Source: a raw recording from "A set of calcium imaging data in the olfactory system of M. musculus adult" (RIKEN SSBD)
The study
The authors use in vivo two-photon GCaMP imaging in adult mice to compare activity during nasal airflow and during odors, in sensory neuron cell bodies, their axon terminals in olfactory bulb glomeruli, and mitral/tufted cells.

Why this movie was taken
It is one trial of a series that also includes odor trials such as benzaldehyde; here the stimulus is an increase in nasal airflow (rates unknown). It films olfactory bulb glomeruli, probably mitral/tufted cell dendrites (inferred). The GCaMP variant is not recorded. Artificial sniffing runs at about one cycle per 0.6 s (inferred). Stimulus times are not recorded; onset at about 43 s is inferred from sampled trials of the series, and the end is unknown. Both panels show the same 481 x 24 µm strip. Top: gray fluorescence. Bottom: dF/F against the mean of 36-41 s, blurred: black no change, red +30%, yellow +80%, white +150% or more, blue -25%, cyan -50%. Frames are 0.109 s apart, each the mean of 3 scans, covering 36.0-63.9 s of a 70 s recording. Motion and bleaching are not corrected, so tissue shifts or focus drift can mimic signal changes. The trial was not chosen for its content and may be uneventful.

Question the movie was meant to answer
Does fluorescence in this strip change when nasal airflow is increased, and if so where, when and in which direction?

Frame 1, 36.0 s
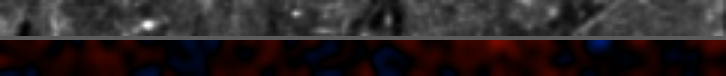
Olfactory sensory neurons send their axons from the nose into glomeruli of the olfactory bulb, where they excite the apical dendritic tufts of mitral and tufted cells, while periglomerular and short-axon interneurons restrain both sides of the synapse. This strip crosses that layer. Its GCaMP probably sits in mitral/tufted dendrites, so brightness would report calcium entering through synaptic receptors and voltage-gated channels. The fine-grained neuropil, a slender oblique process and a few compact bright spots, perhaps cell bodies or thick dendrites, fit this picture; the dark gaps are probably blood vessels or unlabelled cells, and glomerular borders are not obvious.

From other work, many sensory neurons respond to airflow pressure as well as odorants, so each inhalation can drive glomeruli even in clean air. Stronger flow could raise calcium by adding sensory drive, or lower it where inhibition wins. The experiment tests which happens.

Now the network is in its baseline state, probably paced by artificial sniffing about every 0.6 s. Fluorescence lies close to the reference mean, with weak rises and dips scattered along the strip and no strongly active glomerulus. These small deviations could be ongoing sniff-locked activity, detector noise or slight tissue movement; one frame cannot separate them.

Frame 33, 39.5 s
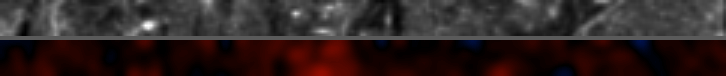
The glomerular network is already being driven rhythmically, before the inferred onset of stronger airflow. Mitral/tufted neuropil at the left end brightens and dims by about 4-5% either side of its mean roughly every 0.6 s, peaking near 36.5, 37.1, 37.8, 38.4 and 39.0 s, and a wide domain right of the central dark gap follows in step at about 3%. The period matches the inferred artificial sniff, so each inhalation probably makes sensory axons release some glutamate even without added flow. In other mice, sensory-neuron terminals lock to the sniff rhythm without odor, partly through mechanosensation (PMC7378796).

At 39.5 s the neuropil around the small cluster of bright spots left of the gap rises together by about 10% across roughly 45 µm. That is narrower than the median mouse glomerulus, about 78 µm (PMC12686850), so it could be part of one glomerulus receiving a stronger pulse. Sideways movement with the sniff is far too small to explain the rhythm, though movement in depth cannot be excluded. An airflow effect must exceed these swings or outlast a sniff.

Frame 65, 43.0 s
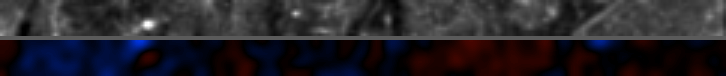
The glomerular network keeps its sniff-paced baseline rhythm, with no airflow response yet. The bright-spot cluster falls back to its mean by 39.8 s, rises again to about +6% at 40.0 s and is near zero by 40.6 s. These are successive pulses of decreasing size, not one slow clearance of calcium, so a few inhalations probably happened to drive this patch more strongly.

Left-end neuropil dips to about -6 to -10% at 41.1, 41.7, 42.3 and 42.9 s and recovers between. Each dip is a trough of the same 0.6 s rhythm, riding on a slight decline of the domain's mean, and needs no burst of interneuron inhibition. The domain right of the central gap cycles in step, and its weak rise across about 90 µm at 43.0 s is the start of another upswing. The paired dip and rise beside the brightest spot at 43.0 s coincides with a shift of up to about half a micrometre in the left half, so it is probably movement.

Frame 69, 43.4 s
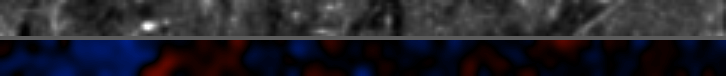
The glomerular network completes one more sniff-sized cycle, and no airflow response has appeared. Neuropil right of the central gap rises to about +6% at 43.1 s and falls to zero by 43.4 s, while the left end climbs to about +1% at 43.2 s and drops again to -6%. Both swings have the size and 0.6 s timing of the cycles since 36 s, so each inhalation probably still delivers a small, brief input to several glomeruli. Such quick falls have recurred in every cycle, so this one does not by itself point to a focus shift, and the rapid reversal argues against steady inhibition.

Dendrites just right of the brightest spot rise by about 5% across some 60 µm from 43.2 s, outside the rhythm. The tissue shifts by about half a micrometre at 43.3-43.4 s, beside the movement-sensitive brightest spot, so displacement is as likely as new input.

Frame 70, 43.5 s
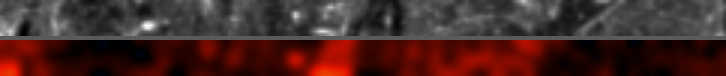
The glomerular network now brightens in several places at once, the strongest candidate so far for an airflow response. Within one frame, neuropil around the bright-spot cluster beside the central gap rises by about 25% across 30 µm, reaching about +35% at its lower edge, and its spots brighten without moving sideways. This overlaps the patch that rose weakly at 39.5 s, so a glomerulus with fluctuating baseline drive may now be receiving stronger input.

Neuropil right of the gap rises by about 15% across some 90 µm, and the far left end by about 20%, while the left-end dip vanishes. Such near-synchrony would fit one inhalation driving sensory axons into several glomeruli, whose mitral/tufted tufts then take up calcium with differing strength.

The rises are already two or more times the baseline sniff swings and lie near the inferred onset. The tissue is, however, still recovering from the shift at 43.3-43.4 s, so movement could contribute. Because the sniff rhythm was present before, rhythm alone would not identify an airflow effect; size and persistence would.

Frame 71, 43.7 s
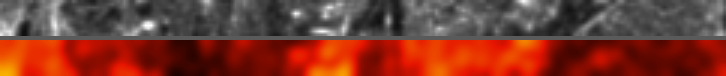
The glomerular network now rises well above its baseline fluctuations, the first change that looks like a real airflow response. In under 0.2 s, neuropil around the bright-spot cluster, about 90 µm right of the central gap, and about 40 µm at the left end climb from weak rises to roughly +30 to +50%. Baseline sniff swings mostly stayed below 10%.

Stronger flow has probably made sensory axons release more glutamate, depolarising mitral/tufted tufts so that calcium enters through NMDA receptors and voltage-gated channels; external tufted cells may amplify this within each glomerulus. So fast a rise fits GCaMP binding calcium.

The drive is uneven. Dendrites right of the brightest spot rise only about 10-15%, and the response falls off sharply before the oblique process, perhaps at a glomerular border. The cluster leads: it is about 0.1 s further along its rise than the two larger patches. Structures hold position to within a small fraction of a micrometre, so a sideways shift cannot explain the rise. Focus drift remains possible, especially at the left end, where a process brightens conspicuously. No region shows clear suppression.

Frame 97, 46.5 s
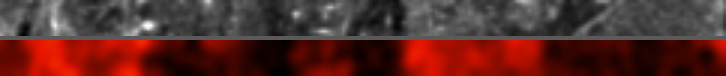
Two glomerulus-sized domains now give a clear calcium response, which peaks within a second of onset and then decays while its borders stay fixed. The left-end domain, about 97 µm wide up to the brightest spot, and the one right of the central gap, about 92 µm wide, climb together and both peak near +80% at 44.3-44.4 s. Such filling with sharp edges fits mitral/tufted tufts sharing one glomerulus's sensory input and makes movement an unlikely main cause.

The sniff rhythm rides on this response. Both domains crest again near 45.0, 45.6 and 46.2 s and dip between, each crest lower than the last, reaching a trough of about +25% at 46.5 s. Each inhalation probably still renews sensory glutamate release while the average drive falls, through receptor adaptation, interneuron inhibition or weakening airflow.

The bright-spot cluster reaches about +40% at both 43.8 and 44.3 s, then declines somewhat faster, still pulsing. Tissue around the oblique process peaks at only about +30% near 43.9 and 44.5 s. The neuropil between the left domain and the cluster stays near +20%, and no region is clearly suppressed.

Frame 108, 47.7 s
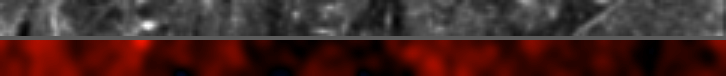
The two responding glomerular domains go on pulsing with the sniff while their average response falls. The left end rebounds to about +38% and the right domain to about +30% at 46.8 s; both sag to about +20% at 47.2 s, recover to about +28% and +24% at 47.4 s, then drop to about +10-15% at 47.7 s. The low level at 46.5 s was one trough of this rhythm, not the end of the drive.

The crests remain 0.6 s apart and in step, as they were before the airflow increase, so each inhalation probably triggers glutamate release from sensory axons and fresh calcium entry into mitral/tufted tufts. The tissue moves sideways with the sniff by only about 0.1 µm, and the pulses fill the same sharply bounded domains, favouring calcium over movement.

The decline of the average, while the pulses persist, would fit sensory neurons adapting to a sustained component of the flow, with presynaptic inhibition as an alternative. The bright-spot cluster also pulses, to about +15%, so it is still driven. No region shows clear suppression.

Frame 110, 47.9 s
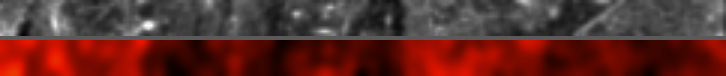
Both glomerular domains are driven again by the next sniff-paced pulse. From the trough at 47.7 s, mitral/tufted neuropil at the left end and right of the central gap brightens in about 0.2 s from roughly +12-14% to about +20%, with patches near +30% at the left end. The rise comes on the 0.6 s schedule, as expected if each inhalation renews glutamate release from sensory axons and calcium enters faster than it is cleared.

The left domain again stops sharply at the brightest spot and the right one begins sharply at the gap, which favours synaptic drive. The bright-spot cluster rises as well, to about +10%, so its input also continues. Dendrites just right of the brightest spot stay near baseline, without clear suppression. A sideways shift of up to about 0.4 µm in the right half begins now and could add a little to the weaker lift there.

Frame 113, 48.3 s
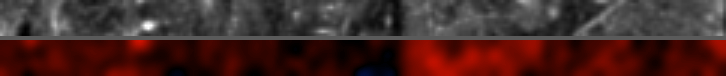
The pulse crests and ends in both glomeruli at the same time, but it is larger on the right. Mitral/tufted neuropil right of the central gap peaks near +30% at 48.0 s and falls to about +16% by 48.3 s; the left-end domain peaks near +23% in the same frame and falls to about +9%. Each loses some 13-14 percentage points, so the right glomerulus is not holding its calcium longer. It simply starts this fall from a higher crest.

The shared timing fits one inhalation driving both sets of sensory axons, and the larger right pulse may reflect variable input from cycle to cycle. Tissue around the oblique process, which usually responds weakly, also peaks at about +15%. A shift of about 0.4 µm in the right half coincides with the crest, so movement may enlarge it there.

The left-end trough comes about 0.6 s after that at 47.7 s. A small raised spot persists beside the brightest spot. A faint dip beside the gap lies in dim tissue, where small fluctuations look large, so it is poor evidence of suppression.

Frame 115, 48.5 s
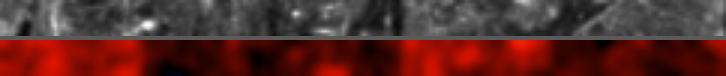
Both glomeruli start the next pulse together. Left-end mitral/tufted neuropil lifts slightly at 48.4 s, then climbs within one frame to about +20%, filling the same domain and stopping sharply at the brightest spot. Neuropil right of the central gap also rises, from about +16% to +20%. The rise is smaller there mainly because calcium left from the large previous pulse had not fallen as far. The timing, about 0.6 s after the previous rise, again points to an inhalation driving a burst of glutamate from sensory axons.

The bright-spot cluster reaches about +11%, with somewhat more at its lower edge, and is already near its crest while the larger domains are still climbing. It also led at 43.5 s, so its input may reach threshold slightly sooner in each sniff. The faint dip beside the gap disappears, showing that it was not sustained suppression.

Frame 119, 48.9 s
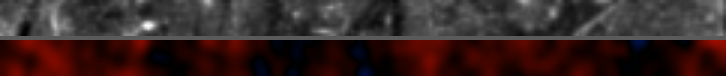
The pulse crests and clears in both glomeruli together. Left-end mitral/tufted neuropil reaches about +28% at 48.6 s and the domain right of the central gap about +22% in the same frame; by 48.9 s both have fallen to about +8-9%. This trough comes about 0.6 s after the last, in line with sniff-paced input: calcium is probably cleared from the tufts once each inhalation's glutamate release stops.

Along the left domain's upright process the signal crests highest, near +35%, and stays near +13% at the trough, about twice the level of the neuropil between it and the inner edge. Denser labelled dendrite, stronger calcium entry or slower clearance in a thick process could each explain this.

The bright-spot cluster crested at 48.5 s, about one frame before the larger domains, and is near baseline by 48.9 s. Its pulse was weaker and slightly early, not absent. Scattered faint dips at the trough, mostly in dim tissue, do not show suppression.

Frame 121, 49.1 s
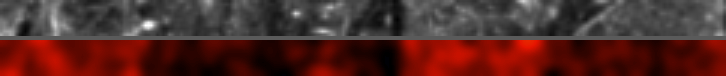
Both glomeruli start another pulse, so the sniff-paced drive continues. Mitral/tufted neuropil right of the central gap brightens first, to about +12% at 49.0 s and +20% at 49.1 s across its usual domain. The left end barely moves at 49.0 s, then fills to about +17% up to the brightest spot. That one-frame lead is too short to establish a latency difference, since the two domains have otherwise cycled in step.

The rise comes about 0.6 s after the previous one, so another inhalation has probably triggered glutamate release from sensory axons onto both sets of tufts. The bright-spot cluster has already reached about +8% at 49.0 s and gains no more at 49.1 s, again slightly ahead of the larger domains. The scattered dips mostly vanish, confirming they were not sustained suppression. The unchanged domain borders favour synaptic calcium over movement.

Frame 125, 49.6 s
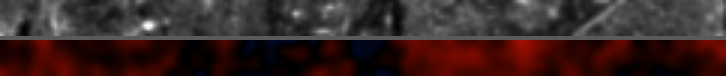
The pulse crests in both glomeruli at 49.2 s and clears by 49.6 s. Mitral/tufted neuropil right of the central gap peaks near +25%, holds most of that at 49.3 s, then sinks to about +11%. The left-end domain peaks near +18%, brightest along its upright process, and falls to about +6-7%. Both reach their troughs together, on the 0.6 s sniff schedule.

The right domain begins to fall about one frame later in this cycle. Over the pulses since 46.5 s, however, the two domains have kept time to within about 0.01 s on average, so this does not show that the right glomerulus clears calcium more slowly. A slightly longer burst of sensory-axon release in this one inhalation would be enough.

Between the brightest spot and the gap, patchy dips appear at the trough. They are faint, shifting and partly in dim tissue, so inhibition is possible but not established. The next pulse has not yet begun.

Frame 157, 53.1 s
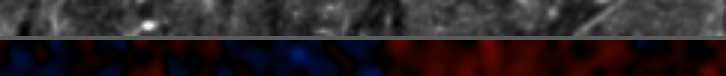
The airflow response has lost most of its average level, but both glomeruli still pulse with every sniff. Left-end mitral/tufted neuropil crests at about +17% at 49.8 s and still reaches about +12% at 52.7 s; the domain right of the central gap crests at +10-19%. Crests arrive every 0.6 s and return almost to baseline between, so the average over a cycle falls only to about +5% on the left and +7-10% on the right. At 53.1 s the left end happens to be in a trough, just below baseline.

The swings are now about as large as before the airflow increase or slightly larger, whereas the sustained component has shrunk roughly tenfold since 44.4 s. Adapting sensory neurons could lose their steady response while still answering each inhalation; inhibition could do the same.

The bright-spot cluster also pulses, to about +3-10%, and dips just below baseline in its troughs. These dips belong to the rhythm, and its average remains at or slightly above baseline, so they do not show suppression.

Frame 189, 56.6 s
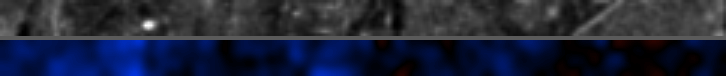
The glomeruli keep pulsing until about 55.7 s; then the drive breaks off and much of the strip falls below its reference level. Through 55.3 s the domain right of the central gap crests near +13% each sniff. The left end still swings by about 10 percentage points but around an average near zero, so its dip at 54.3 s was one trough.

At 55.7-55.8 s the pulse is stunted, reaching only about +1% on the left and +7% on the right. From 55.9 s mitral/tufted calcium falls without a normal next pulse, to about -11% on the left and -4% on the right by 56.6 s. The extra airflow probably ended here: in an odor trial of the same series, the left domain changes abruptly at this same time after onset near the same moment.

Falling below baseline suggests that the tufts are losing not only the extra input but also the small sniff-driven input present before it. Adapted sensory neurons, lingering inhibition or weaker airflow could each do this. Persistence is needed to establish suppression.

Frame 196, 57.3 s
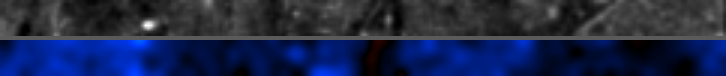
The glomeruli now sit below their earlier resting level, and the dip takes on the shape of the two domains that responded most. Left-end mitral/tufted neuropil deepens from about -13% to -16% by 57.3 s, most strongly up to the brightest spot. The domain right of the central gap reaches about -10%, eases to -7% at 57.0 s and then falls to about -12%. Tissue around the oblique process stays within a few percent of baseline, and the bright-spot cluster lies between, near -10%.

The rhythm has shrunk along with the level. The two domains still rise together near 57.0 s, but only by 2-3 percentage points, against about 10 before 55.5 s. Loss of the sniff-driven pulses themselves fits less sensory glutamate reaching the tufts and makes true suppression more plausible. Adapted sensory neurons, lingering presynaptic inhibition or weaker airflow could all cause it.

Bleaching fits poorly, because in the odor trial of this series the left domain ends at its starting level. Sideways displacement is only about 0.2 µm, though a slow change of focus cannot be excluded.

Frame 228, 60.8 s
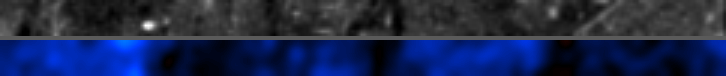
The two glomeruli that responded most strongly stay suppressed, and their sniff pulses have almost disappeared, so the fall that began near 55.9 s has become a lasting state. Left-end mitral/tufted neuropil holds near -17%, deepest beside the brightest spot, and the domain right of the central gap near -13%. Their 0.6 s swings are now only about 1% either side of the mean, compared with about 3-5% before the stimulus. The bright-spot cluster sits near -9% and tissue around the oblique process near -3%.

Along the strip the dip is deepest where the baseline rhythm and the airflow response were largest. That is the pattern expected if mitral/tufted tufts have lost the sniff-driven glutamate they received before the stimulus. The small tissue movements continue unchanged, so neither they nor bleaching explains the loss of pulses, although slow focus drift could add to the level.

Several seconds is long for a single bout of fast GABA release, so adaptation of sensory neurons or reduced airflow seems likelier. In mice given 30 s of odor, reduced glomerular responses lasted minutes and were traced to the sensory neurons (PMC4585128). No recovery is evident.

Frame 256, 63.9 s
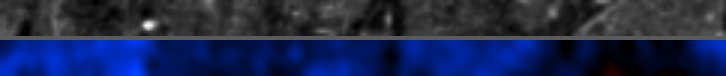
The two responding glomeruli stay below their earlier resting level to the end, with only a hint of returning rhythm. Left-end mitral/tufted neuropil remains near -15 to -17%, deepest up to the brightest spot, but lifts briefly to about -12% at 63.0 s and -13% at 63.6 s, about one sniff apart. The domain right of the central gap eases to about -8% at 61.8 s and returns to about -13%. A few inhalations may again be driving the tufts weakly.

The dip remains graded. The bright-spot cluster, whose response was about half as large, sits near -9%, and tissue around the oblique process near -3%. Uniform bleaching cannot produce this gradient, and in the odor trial of this series the left domain recovers fully over the same period. Slow focus drift remains possible.

Overall, stronger airflow probably drove mitral/tufted calcium from about 43.5 s to 55.8 s: a large sustained rise that faded within seconds, on top of sniff pulses that were present beforehand. Afterwards both the level and the pulses fell below their starting values. Sensory adaptation or reduced airflow would fit, but without stimulus records the cause remains open.

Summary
Sensory axons from the nose release glutamate in olfactory bulb glomeruli, exciting mitral/tufted dendrites while local interneurons restrain transmission. GCaMP, probably in those dendrites, reports the resulting calcium. From 36 to 43.4 s the network already pulsed weakly every 0.6 s, by about 3-5% either side of the mean in the most active domains, as expected if each artificial sniff drives some sensory input. At 43.5-43.7 s calcium rose across the strip. Two domains of about 92-97 µm, each probably a glomerulus, responded most, both peaking near +80% at 44.3-44.4 s. A bright-spot cluster between them reached about +40% and led slightly. The sustained rise faded to about a tenth by 51-52 s, but sniff pulses continued in step until about 55.7 s. Calcium then fell below reference, to about -17% in the left domain and -12% in the right one, with pulses reduced to about a third of their starting size or less, and stayed low to 63.9 s.

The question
Yes, fluorescence changes, with airflow as the probable cause. It increases from 43.5 s, near the inferred onset, is half-risen by 43.6-43.7 s and peaks at 44.3-44.4 s. The increase is strongest in the left-end domain and the one right of the central gap, about half as large in the bright-spot cluster, and roughly +20-30% elsewhere. It decays while sniff pulses persist, and a decrease begins near 55.9 s, when the extra airflow probably ended: an odor trial of the same series changes abruptly at the same time. The decrease is deepest where the response was largest. Sideways movement of a few tenths of a micrometre cannot explain the large rise, and bleaching does not explain the later dip, since the left domain ends at its starting level in the odor trial. Slow focus drift could add to the dip. Stimulus times are not recorded, this is one trial, and neither a no-stimulus trial nor a calcium-insensitive marker was available.

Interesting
1. The stronger airflow mainly added a sustained calcium rise. That rise shrank roughly tenfold in seven seconds, while the sniff pulses, present beforehand, at most about doubled and remained slightly above baseline size until 55.7 s. Sensory neurons may adapt to steady flow yet still follow each inhalation. Confidence is high for the time course, low for the mechanism. Record nasal pressure and image sensory axon terminals.

2. The undershoot came with a collapse of the sniff pulses, to about a third of their baseline size or less in both strong domains, while the small tissue movements continued. The left domain behaved similarly during benzaldehyde, losing its rhythm as its level fell by about 11%. This suggests a floor reached when sniff-driven input is removed. Confidence is moderate that it is biological, low for the cause. Vary airflow duration, measure flow afterwards, and add no-stimulus trials.

3. The bright-spot cluster led the two large domains by about 0.06 s in the sniff rhythm, both before and during the airflow increase, and rose about 0.1 s earlier at onset. Earlier sensory input or more tufted-cell dendrite could explain this; in other mice, inhalation-linked latency varies among cells (PMC6597857). Confidence is moderate for the lead. Scan faster and identify the labelled cell types.

